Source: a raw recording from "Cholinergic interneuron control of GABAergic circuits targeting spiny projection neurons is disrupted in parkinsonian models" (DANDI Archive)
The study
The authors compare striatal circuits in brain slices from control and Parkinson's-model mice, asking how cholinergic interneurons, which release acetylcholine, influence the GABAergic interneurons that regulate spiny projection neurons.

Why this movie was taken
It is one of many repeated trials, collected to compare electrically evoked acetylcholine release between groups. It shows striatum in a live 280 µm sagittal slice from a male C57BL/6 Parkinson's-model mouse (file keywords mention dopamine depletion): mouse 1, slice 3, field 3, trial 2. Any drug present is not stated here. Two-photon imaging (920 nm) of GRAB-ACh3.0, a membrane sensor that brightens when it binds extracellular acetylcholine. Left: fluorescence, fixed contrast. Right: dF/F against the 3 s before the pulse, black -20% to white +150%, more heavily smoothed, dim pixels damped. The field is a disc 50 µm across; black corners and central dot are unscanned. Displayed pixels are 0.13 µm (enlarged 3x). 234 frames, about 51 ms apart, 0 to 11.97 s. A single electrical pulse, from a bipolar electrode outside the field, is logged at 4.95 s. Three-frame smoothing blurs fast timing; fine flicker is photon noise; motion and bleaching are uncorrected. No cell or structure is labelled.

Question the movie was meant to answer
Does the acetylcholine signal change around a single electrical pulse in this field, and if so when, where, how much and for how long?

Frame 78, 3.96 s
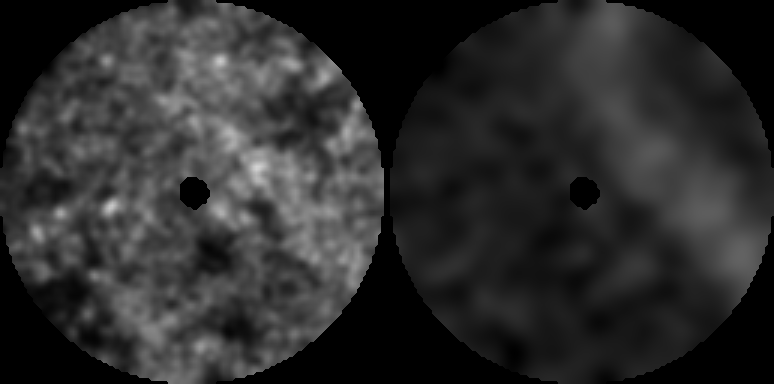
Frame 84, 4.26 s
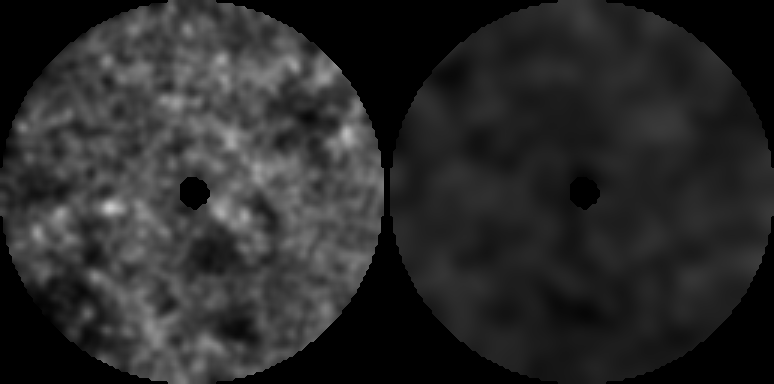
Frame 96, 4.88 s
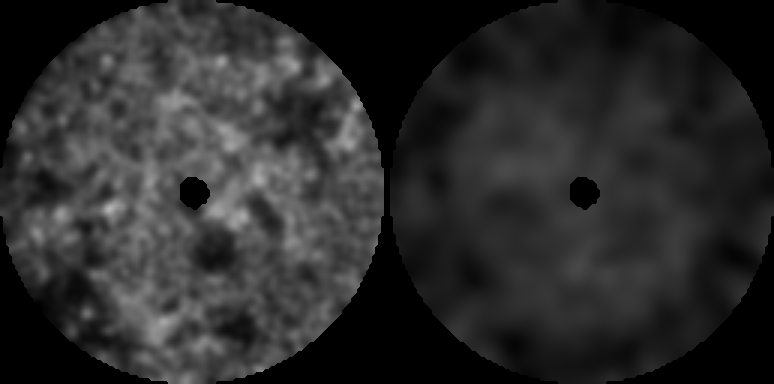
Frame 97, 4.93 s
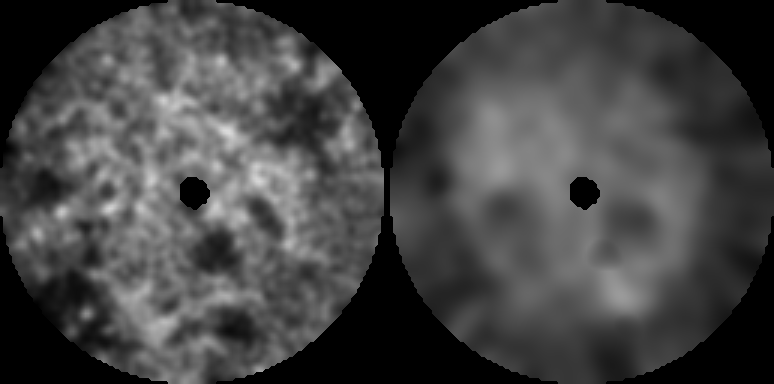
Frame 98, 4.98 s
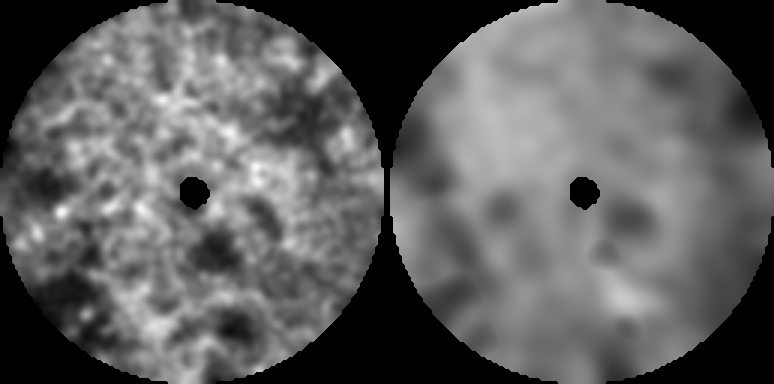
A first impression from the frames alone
Spontaneous, band-shaped acetylcholine release about 1 s before the pulse. Seen: GRAB-ACh3.0 brightens along a band about 8 to 13 µm wide, by nearly 40% on its axis at 4.01 s, then halves in about 0.15 s, while the neuropil on the other side stays within about 2% of rest. The band is not concentric with the scan. A stray flash or electrical transient in a spiral scan should draw an arc or ring around the centre, so the oblique course favours a tissue source. Inference: several release sites along one cholinergic axon, or a few neighbouring branches, fired together, giving a territory with a fairly sharp edge rather than scattered puncta. In a slice from a Parkinson's-model mouse this could be useful as a unit event to compare with the evoked volley. The sensor-poor gap on the outer side may sharpen that border, so the true territory could be wider or extend outside the field.

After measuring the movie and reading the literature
One unprompted acetylcholine flash along a narrow band
In one of six recordings, about one second before the electrical pulse, a strip of brain tissue roughly 10 µm wide and at least 40 µm long briefly lit up with what looks like released acetylcholine, reaching about half the brightness the pulse later produced there; which axon or axons fired is unknown.

What cannot be tested comes first. The recordings contain no tetrodotoxin, no acetylcholine-insensitive sensor and no labelled axon, and other trials of this field were not provided. The cause is therefore inferred, from one event in one of six movies.

The event itself is clear. About one second before the shock, a strip rose to 0.38 dF/F, about 30 times its baseline noise, within about one 51 ms frame. It was 9-10 µm wide at onset, ran off the field at both ends and did not move sideways. The pooled inner field stayed within 2%, although bins beside the band reached 0.07-0.20 and two farther in 0.03-0.06, so its edge is graded. It was not uniform: relative to the evoked response it doubled from 0.39 at the top to 0.80 at the lower right.

It behaves like acetylcholine binding the sensor. In fine texture, brightening scaled with local sensor brightness, far above quiet windows (slope 0.24 against -0.035±0.037), though less than a pure gain predicts, a shortfall the evoked response shares. Texture correlation held steady, which argues against a local focus change. Decay took 0.19 s against 0.21 s after the shock, as expected of any input to the same sensor. The shock shows that the scan runs from rim to centre, so an electrical transient would draw a ring. Smoothing over three frames or a mis-set detector offset could alter size or timing, but could not draw an oblique band.

The first reader suspected that missing sensor sharpened the outer border. That does not hold: the outer corner is bright and responds to the shock, yet reaches only 0.19 of its evoked response.

Who fired is open. Near-simultaneous release along a corridor suits one axon stretch, or several neighbours. Spiking of one patched interneuron released acetylcholine reliably in slices, and unprompted local dopamine events occur there (PMC10611775). Against a single ordinary spike, these cells fire tonically, yet I found one event. None appeared in five other movies; an injected copy would have been plain in three, marginal in one and missed in one, leaving about 32 s of informative time. No rate, and no link to the disease model, can be claimed.

The passages of the source paper that I read report evoked release only. Its baseline window, the second before the shock, contains this event; on this trial alone that lowers the field's evoked value from 0.73 to 0.69.

What is left as new is modest: one unprompted acetylcholine event in a slice, with its outline measured.

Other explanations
1. Several neighbouring cholinergic axons or cells together, about 35%. FOR: half the evoked amplitude over a 10 µm strip, graded and uneven; rare. AGAINST: pooled inner field at 0. Not separable from one axon here.

2. Discharge of a damaged or cut axon, or mechanical disturbance of the slice, about 10%. FOR: a one-off. AGAINST: no movement measured. Otherwise untested.

3. Light leak, electrical transient or scan artefact, about 2%. AGAINST: the pulse shows the scan runs rim to centre (at f97 dF/F about 0.5 at r 3-15 µm, 0.14-0.18 at r>18), so a transient would draw a centred ring; the band is oblique, lasts several frames and scales with sensor texture.

4. Motion, focus shift or drifting debris, about 3%. AGAINST: stable texture correlation in the band, texture-scaled change, no travel. The lit side did fit a 0.25 px (0.1 µm) shift at f78-80, as did some quiet frames on that side; it is too small to give 38%.

5. Travelling front or clipped larger territory, about 5%. FOR: outer flank rises a frame later. AGAINST: centre fixed, outer corner has responsive sensor.

6. The logged pulse: excluded; it acts at f96-97.

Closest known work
NEAREST: PMC10611775 (Acetylcholine waves and dopamine release in the striatum), passages opened, checks. Same: acute striatal slices and two-photon imaging; spiking of one patched cholinergic interneuron reliably released ACh seen with GRAB-ACh3.0 (their Supplementary Fig. 2b, not viewed); unprompted local dopamine events, with spontaneous plus evoked together about 1 per minute. Differs: ACh release was driven through the pipette; the spontaneous events were dopamine; ACh waves were in vivo and travelled. LEFT AS NEW: one unprompted ACh-sensor event in a slice with a measured band outline.

PMC8878708 (Striatal Cholinergic Signaling in Time and Space), passages opened, a check: model of short-range, short-lived ACh around release sites; no such event shown.

PMC13320840 (source), passages opened: evoked release only.

PMC6338468, abstract only: synchronous cholinergic neuropil calcium in moving mice.

PMC12711930, abstract only: spatially heterogeneous ACh in behaving mice.

Seven searches found no band-shaped ACh event in a slice; they match titles and abstracts of open papers only.

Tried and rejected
- Scan/flash artefact: pulse timing by radius, rim test; rejected.
- Motion and focus: shift search, local texture correlation; rejected.
- Additive light: raw regression, then detrended regression with null windows; rejected as main cause.
- Processing: the 1-2-1 filter spreads the event by one frame each way and cannot create a band; the damped right panel was avoided; one fixed contrast; detector offset changes only the size (0.33-0.43). Single trial, no averaging; two-dimensional section, so depth is unknown.
- Sensor-poor outer border: normalised to evoked; rejected.
- Travelling front: fitted centre and onset by quarter; not seen within one frame.
- Depression of the later evoked response in the band: 0.76 against 0.74 inner; no sign, weak test.
- Repeats: matched filter with injected controls; the top other hits (16208118 f9, 16208071 f160) show no band.
- Not possible: other trials of this field, drugs, mutant sensor, axon label.

